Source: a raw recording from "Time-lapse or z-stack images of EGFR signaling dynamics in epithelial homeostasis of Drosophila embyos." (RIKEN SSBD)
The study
The collection was made to ask how EGFR-ERK signalling and contact with the vitelline membrane bear on epithelial integrity. It includes control and zygotic Egfr[f24] mutant embryos filmed intact or after infrared laser wounding, cultured mutant tissue fragments, and embryos with an ERK FRET sensor.

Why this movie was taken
It is a close-up of the ventral head, in the region of the salivary gland primordia, of a living Egfr[f24] mutant; no wounding is mentioned for this file. Starting stage was not recorded (about stage 10-11, inferred). Top: Par6-GFP (grey), marking apical epithelial junctions. Middle: same field, Par6-GFP green, histone-RFP (chromatin) magenta. Both are maximum projections of 65 planes, 0.5 µm apart, so depth is lost. Bottom: a 1 µm thick x-z section along the horizontal centre line, coverslip side up. Smooth green surface haze is probably vitelline membrane autofluorescence. 0.187 µm/pixel; 144 frames, one every 3 min, 0 to 430 min (0 = first frame). Black frames (21) are missing time points. The focus range was shifted during recording; bleaching and drift are uncorrected.

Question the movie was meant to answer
How do the surface epithelium, its junctions and its nuclei behave over time in this head region when EGFR is mutant?

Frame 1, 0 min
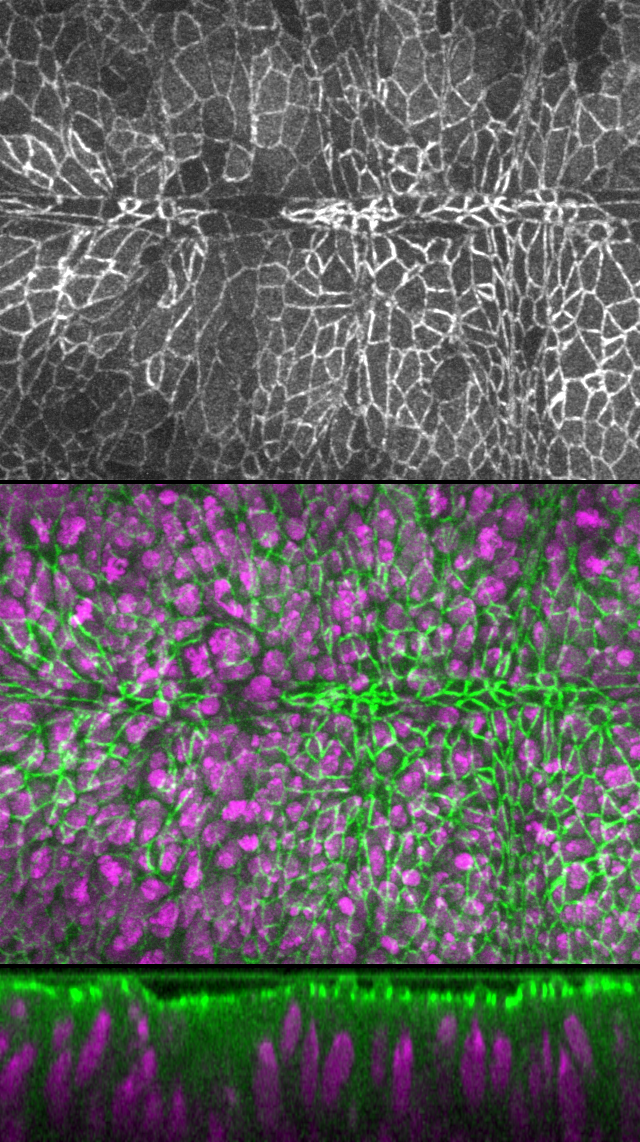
The ventral head epidermis is a single sheet of columnar cells joined near their outer surface by a belt of junctions, which Par6-GFP outlines, while histone-RFP marks the nuclei. In the section, junctions form a thin layer just beneath the vitelline membrane and elongated nuclei hang at staggered depths below, as expected of a tall, crowded epithelium. In wild-type embryos, the salivary placodes constrict their apices and invaginate from such a sheet, while EGFR signalling from the ventral midline, acting through ERK, patterns neighbouring ectoderm, promotes salivary duct over gland fate and supports cell survival. The movie asks whether the sheet stays coherent as these movements proceed without zygotic EGFR.

For now the epithelium is continuous, with no open hole, but it is not uniform. Small, Par6-rich apices crowd along the probable ventral midline, and narrow, aligned cells run across it, probably at folds or segmental grooves. Beside the midline, junctions converge on a small focus, which could be an early constriction site or a rosette; one frame cannot decide. A stretch of the midline has weaker junctions and sits lower in the section, away from the membrane. Some compact, bright nuclei may be dividing or dying.

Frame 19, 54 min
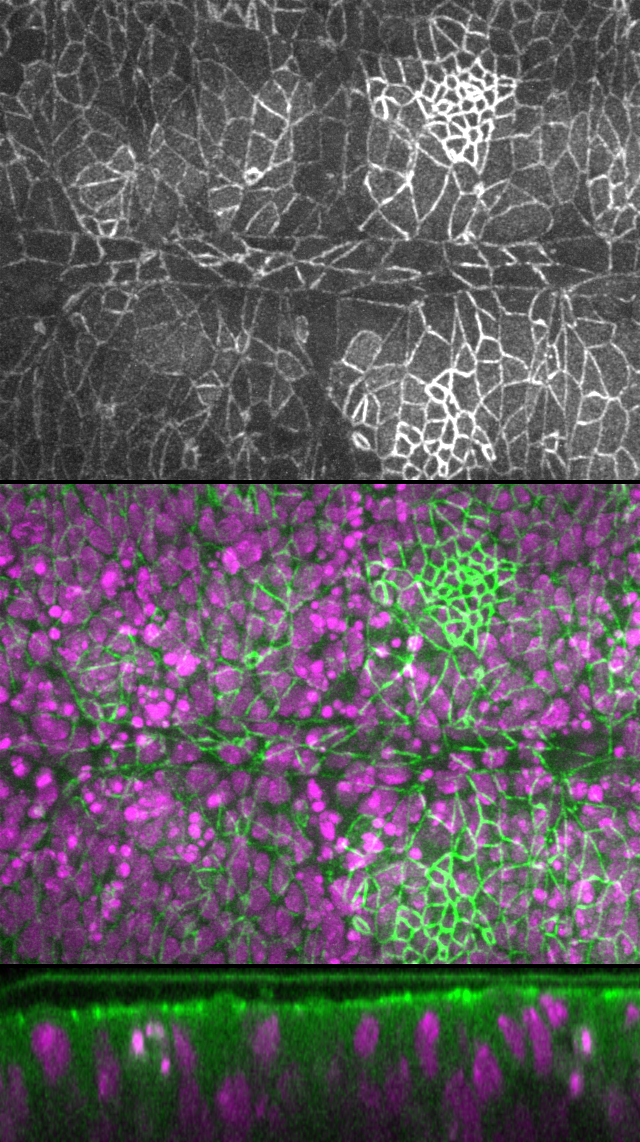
Two patches of ectoderm, one on each side of the ventral midline, have begun constricting their apices, very probably as paired salivary placodes, but one leads the other. Par6-GFP outlines the first patch of narrowed cells by 27 min, and by 54 min it is a tight cluster with concentrated junctions and a median apical area near 7 µm², down from about 11. Its partner, partly out of view, has strong junctions but apices still near 11 µm². Neighbours toward the midline stay broad or stretched. Apical actomyosin probably drives this, as in wild-type placodes (PMC5338918), so constriction can start without zygotic EGFR. The section follows the midline, so it cannot show whether they are invaginating. The focus noted at 0 min lies nearer the midline and does not obviously become either patch.

Cell death is meanwhile spreading. Small, round histone-RFP bodies multiply by 45 min beside the midline and in a band bordering the placodes; their clusters below the junctions suggest apoptotic fragments leaving basally. Lost ERK survival signalling could explain this, since the death gene hid switches on broadly in embryos lacking EGFR (PMC6231689), but there is no control here. The crowded midline apices have given way to sparse, elongated cells, and the surface has dropped from the vitelline membrane, yet no hole has opened.

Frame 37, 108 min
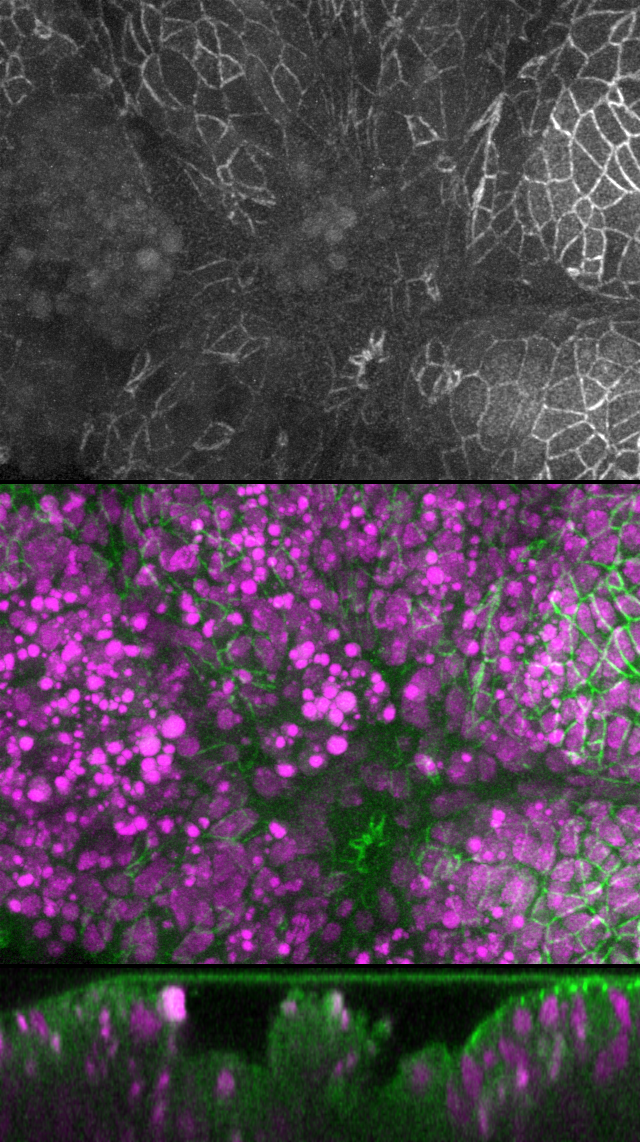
The ventral head sheet loses its continuity between 81 and 99 min as rounded cells push out through its apical face. Single cells already stand above the junctions from 60 to 66 min. By 84 to 87 min the section shows a cluster some 12 to 15 µm wide filling a break in the junction belt, with the belt still present on either side, and by 93 min it reaches the vitelline membrane. A second mass then appears nearer the head's tip and spreads. Large histone-RFP globules crowd both, probably dying cells or macrophages holding corpses. Fragments also lie below the junctions, so cells probably leave in both directions.

Both placodes meanwhile tighten and draw toward the midline through 81 min. By 99 min one has left the visible surface; the other shrinks to puckered apices around a dark pit a few micrometres wide, much as an invaginating placode would. The midline floor also sinks, still lined by weak junctions at 99 min, so these cavities begin as lowered sheet rather than open holes.

The first breach lies beside a placode, not within it, so tearing by placode tension is not shown; death or lost adhesion could each drive the exit. Flanking ectoderm touching the vitelline membrane keeps broad, joined apices, which fits, but does not prove, a supporting role for contact.

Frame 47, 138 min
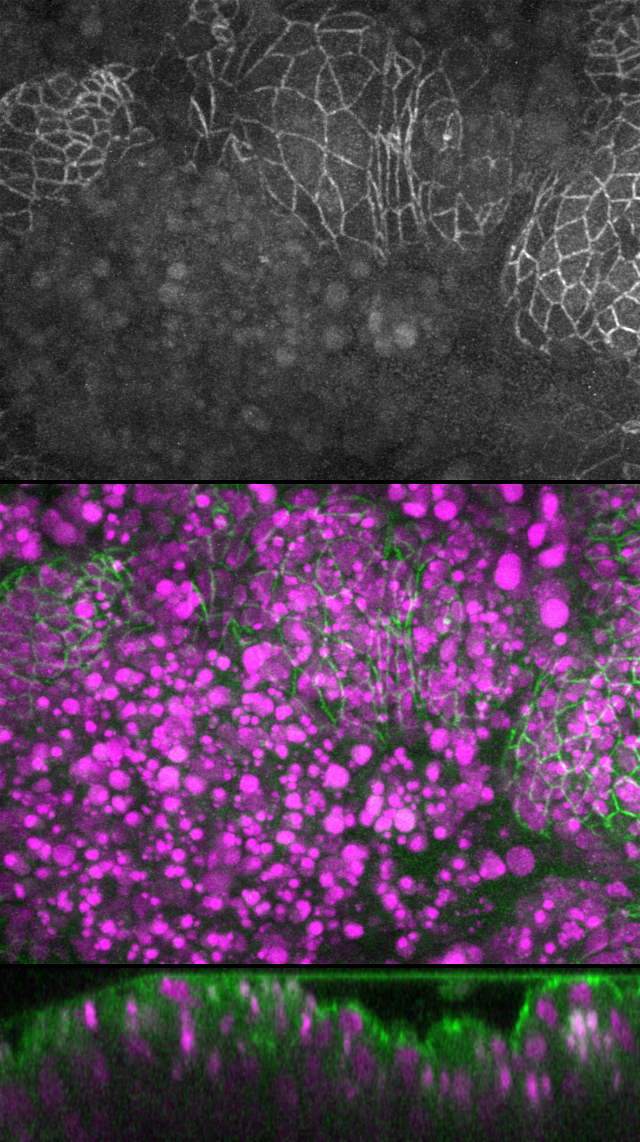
The ventral head breaks down further, and nothing here looks like repair. The puckered placode remnant is gone from the surface by 114 min. At 117 to 123 min the section shows a Par6-GFP patch roughly 20 to 30 µm below the vitelline membrane, beside the mound; this may be an invaginated placode, although it cannot be traced back to the surface. The rounded mass nearer the head's tip keeps expanding. By 138 min, rounded histone-RFP bodies of many sizes, probably apoptotic fragments and corpse-filled macrophages, form an almost continuous junction-poor field linking it to the midline mound. One flanking lobe dims while it slides toward the edge of the field, so its disappearance need not be junction loss.

Epithelium beside this field still holds together. Its cells keep broad, closed apices, and between two lobes a row narrows into parallel strips, probably at a segmental groove or under tension. No continuous Par6-rich cable borders the gap.

Mound and flanking lobes move 10 to 20 µm in roughly the same direction, suggesting embryo rolling or bulk tissue movement more than closure. The section therefore now cuts different tissue, including flank epithelium, so its shallower cavities do not show healing.

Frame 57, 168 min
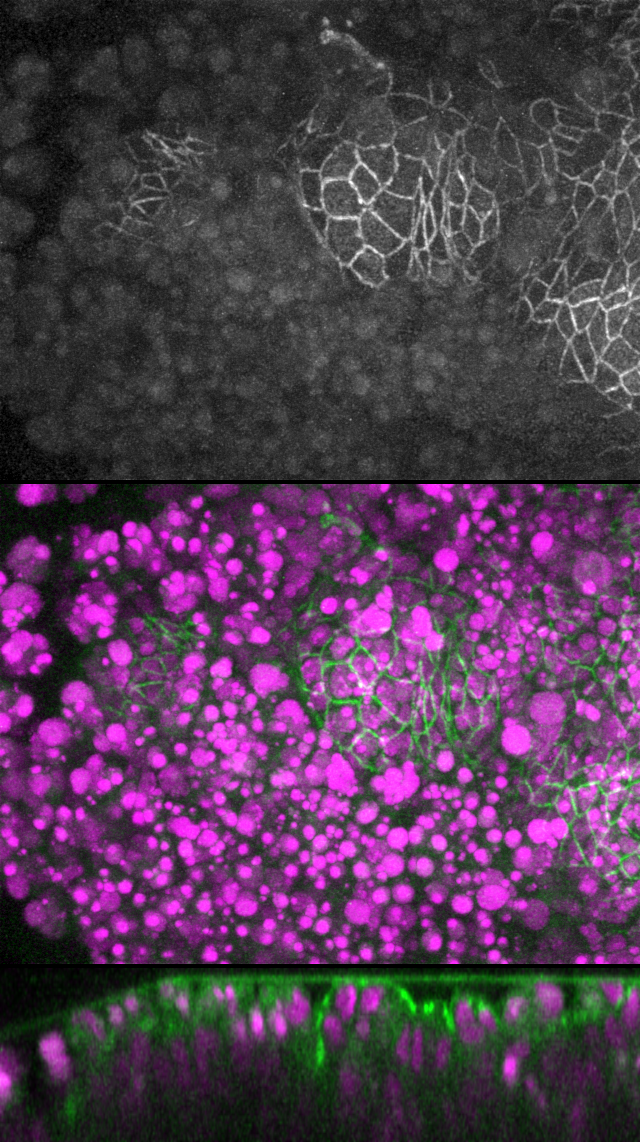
The surviving ventral head epithelium buckles, and its smaller lobe fades from view while its central patch rounds up. The small lobe at the embryo's edge is still a closed, domed sheet at 147 min, but puckers from 153 min. By 159 to 162 min narrow cells fan from two foci with only weak outlines between them, and at 168 min a few dim outlines remain. Fans of this kind fit a sheet folding inward or being pushed beneath the rounded histone-RFP bodies that crowd around it. Junctional disassembly or tearing is not excluded.

The thin strands joining this lobe to the central patch also disappear. The patch rounds up by roughly a quarter in width, its apices shrink and its junctions brighten, perhaps because actomyosin contracts the sheet; folding at its margins or a rise toward the vitelline membrane could add to this. This contraction seals nothing: rounded histone-RFP bodies still surround the patch, and clusters of globules at the embryo's edge resemble corpse-filled macrophages.

Tissue keeps drifting the same way, so the section now cuts the central patch, where a Par6-rich layer turns inward at its edge, perhaps into a fold. The shallower cavities again do not show repair.

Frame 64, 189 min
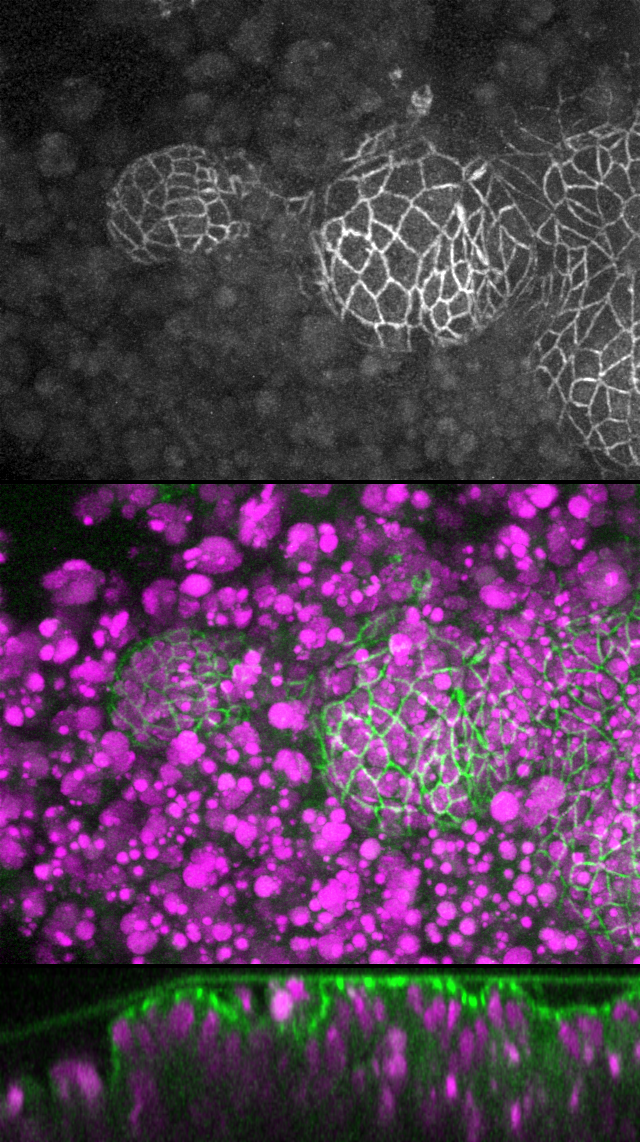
The ventral head epithelium still holds closed, polarized sheets, and the small lobe at the embryo's edge comes back into view. Par6-GFP outlines return there from 171 min and form a rounded dome of small, closed apices by 180 to 186 min. The lobe was probably tucked under or obscured by corpses, then bulged out again; rebuilt junctions are also possible, but division could hardly replace so much tissue this fast.

The central patch expands slightly, to about 36 µm across, and some of its narrow parallel cells regain wider apices. This argues against irreversible contraction of a released sheet. Pressure from below, or less folding, could round both domes.

The section now cuts both: junctions cap elongated nuclei and run down the lobe's outer side, while histone-RFP bodies fill the cleft between them. Some corpses therefore lie outside the epithelium. Thin Par6-GFP strands reach between the domes by 189 min, but the surrounding corpse-filled field remains, so closure is not shown.

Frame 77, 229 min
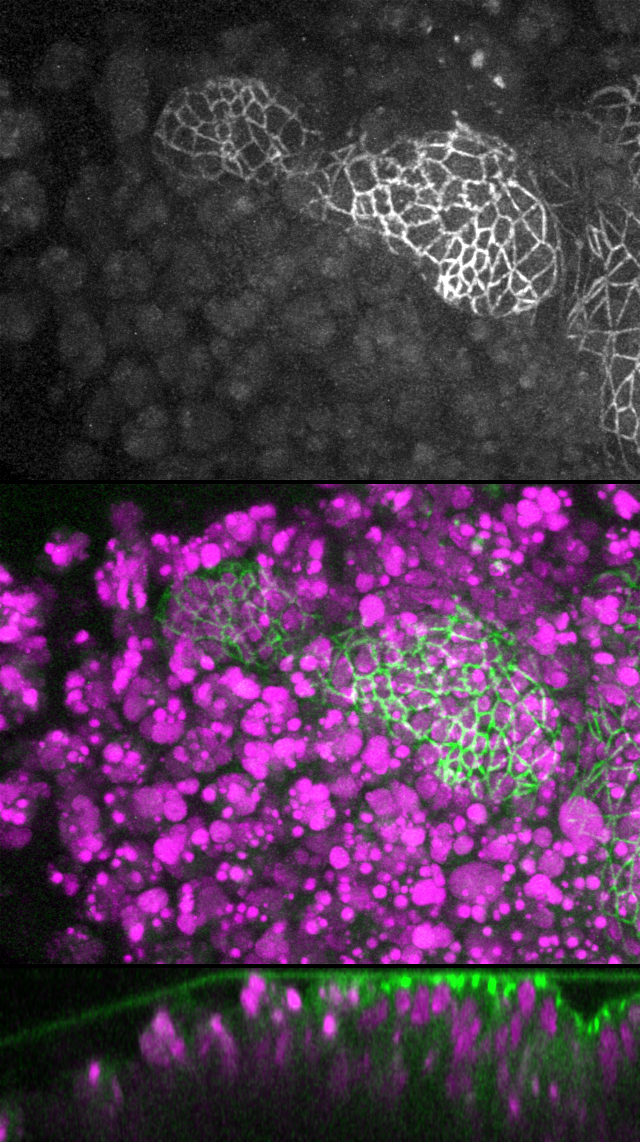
The small lobe and the central patch behave as parts of one folded epithelium. At 195 min the section shows Par6-GFP junctions running almost unbroken through the valley between them. By 201 to 210 min narrow, parallel cells form a clear bridge, probably tissue unfolding from that valley more than new growth.

From 210 min the patch changes from a round dome to an oblique wedge, about 45 by 25 µm, tapering toward the bridge. Its apices become smaller, especially at the end away from the bridge, and junctions look denser; contraction, folding or compression could each do this. A junction-lined cleft now separates it from the flank, so this boundary is probably a deepening groove, not a tear.

Outside the sheet, histone-RFP globules increasingly sit in rounded clusters with dark space between them, probably macrophages loaded with corpses. Par6-rich scraps beside the patch scatter, probably detached epithelial debris. The corpse field gains no covering epithelium, so clearance may be progressing without closure.

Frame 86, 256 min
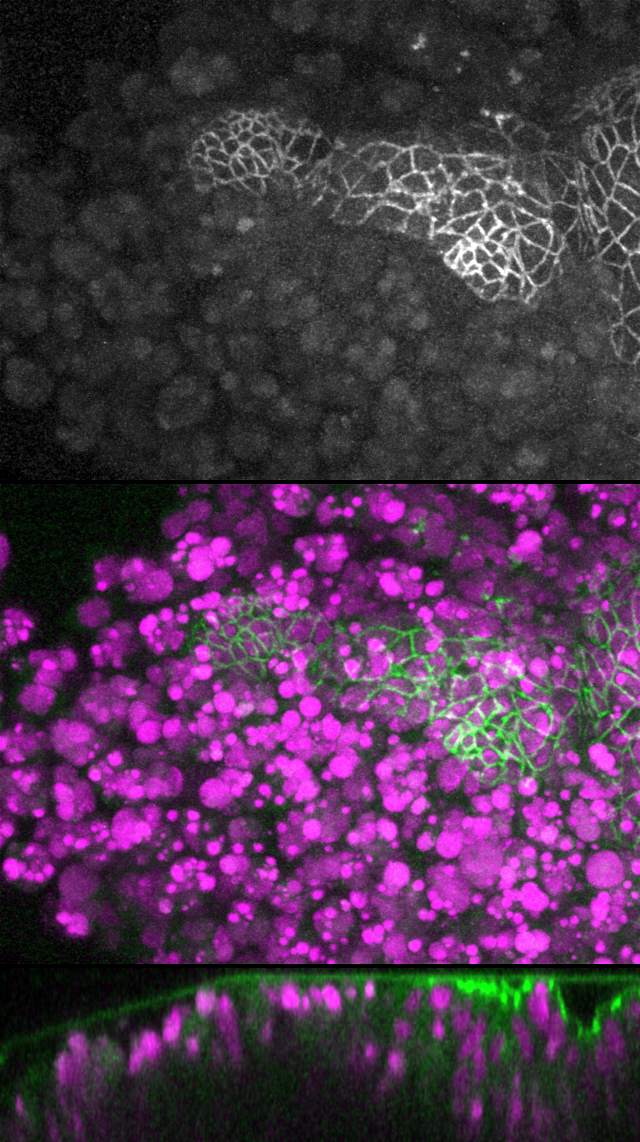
The surviving ventral head epithelium stays joined as it bends and narrows, while the corpse-filled field beside it remains uncovered. From 241 min the wedge kinks into a band, with broad, weakly outlined apices toward the bridge. The end facing the corpse field keeps its tightly packed apices, which by 253 to 256 min form a compact, Par6-rich cluster. Local apical constriction could explain this, but so could a curled edge seen in projection, and bent tissue would stretch some cells as it crowds others.

The small lobe draws a few micrometres closer, but its outline flattens, domes again at 253 min and shrinks at 256 min, so this looks like flexing more than steady contraction. Junction outlines now almost bridge the patch and flank at the surface, yet the section keeps a junction-lined notch between them, supporting a groove in continuous epithelium.

Farther along the section, histone-RFP bodies lie directly beneath the vitelline membrane without a clear Par6-GFP layer, so the sheet has not resealed there. Globule clusters persist, probably corpse-laden macrophages.

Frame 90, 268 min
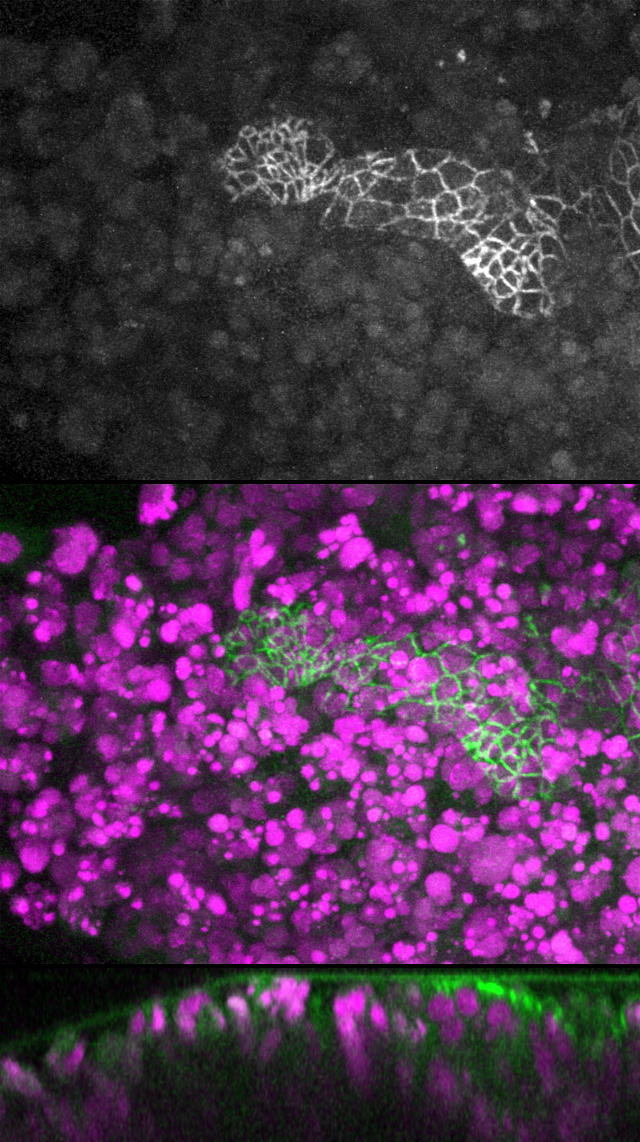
The small lobe buckles and draws its apices together next to the bridge, still joined to the central patch. It flattens by 262 min, then at 265 to 268 min narrow, elongated cells fan from a junction-dense focus where lobe meets bridge. Apical constriction or folding into the valley could each produce this fan, and a projection cannot separate them. The lobe's outer edge moves about 6 µm toward the patch while the patch shifts far less, so the tissue between them is probably shortening or folding.

At the patch's other end, the broad cells curving around the tight cluster narrow or leave view by 265 min, and the cluster's apices look slightly more open at 268 min. This weakens the case for steady constriction there.

The flank's outlines dim and retreat at 268 min, leaving faint strands to the patch, and the section loses its notch. Drift or tissue sinking could explain this, so neither closure nor tearing is shown. Histone-RFP clusters rearrange between frames, consistent with mobile, corpse-laden macrophages, and the field remains uncovered.

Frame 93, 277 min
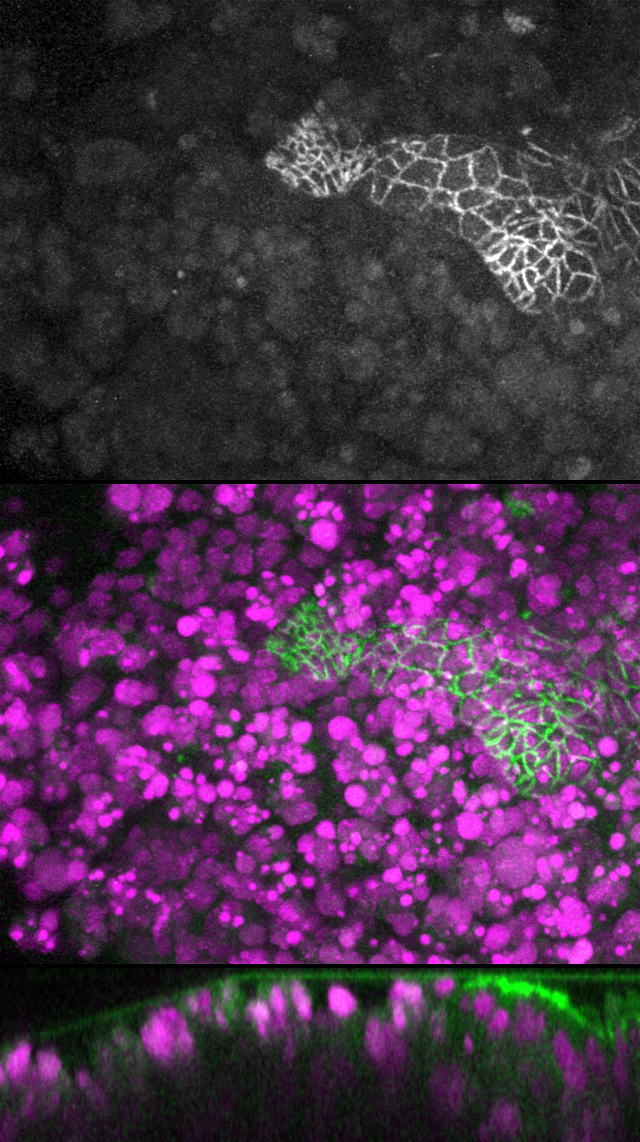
The surviving ventral head epithelium travels mostly as one joined piece, about 6 to 7 µm toward the flank. Lobe and central patch shift by similar amounts and part of the corpse field moves the same way, so bulk tissue movement explains this better than crawling or closure. The small lobe nevertheless narrows from about 19 to 16 µm, and its apices are more crowded by 277 min, consistent with apical constriction or further folding. Its outlines fade at 274 min, while a large rounded histone-RFP mass overlaps it, then return sharply once the mass is gone. A passing corpse-laden macrophage or brief sinking is more likely than junction loss and rebuilding.

At the patch's other end, the tight apices widen, further weakening my suggestion of steady constriction there. Narrow, elongated cells now fan between patch and flank, and the section's junction layer slopes downward toward the flank. This supports continuous epithelium dipping into a groove. Beside it, the corpse field still lacks a covering junction layer.

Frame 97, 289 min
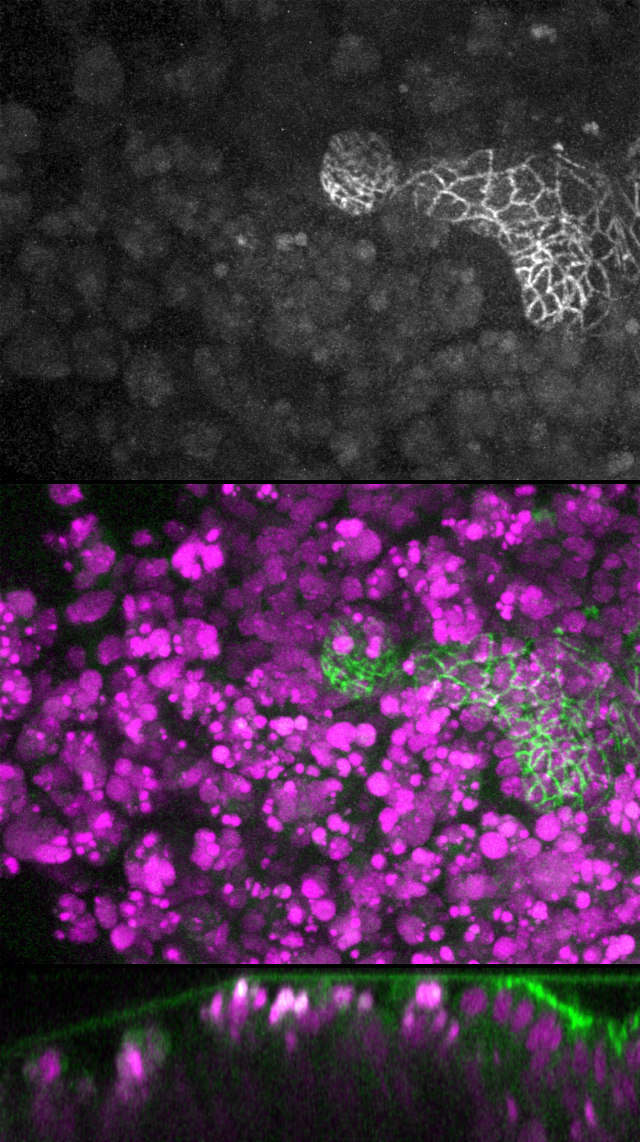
The small lobe rounds into an almost spherical cap, while its connection to the central patch thins to a narrow neck. It still meets the patch broadly at 277 min, but shrinks from about 17 to 12 µm across and has a smooth, circular outline by 289 min, with fine Par6-GFP outlines crowded across it. Cortical tension acting on a sheet with few remaining attachments could round it this way, and the lobe may be starting to pinch off. Folding beneath the surface could look similar, and the section misses the lobe, so neither detachment nor a closed vesicle is shown.

The patch moves several micrometres toward the flank, and its broad end narrows and bends more sharply. In the section, its junction layer descends into a V and rises again on the flank side by 289 min, further support for a groove in continuous epithelium. Histone-RFP clusters keep rearranging beneath the vitelline membrane, still uncovered by a junction layer.

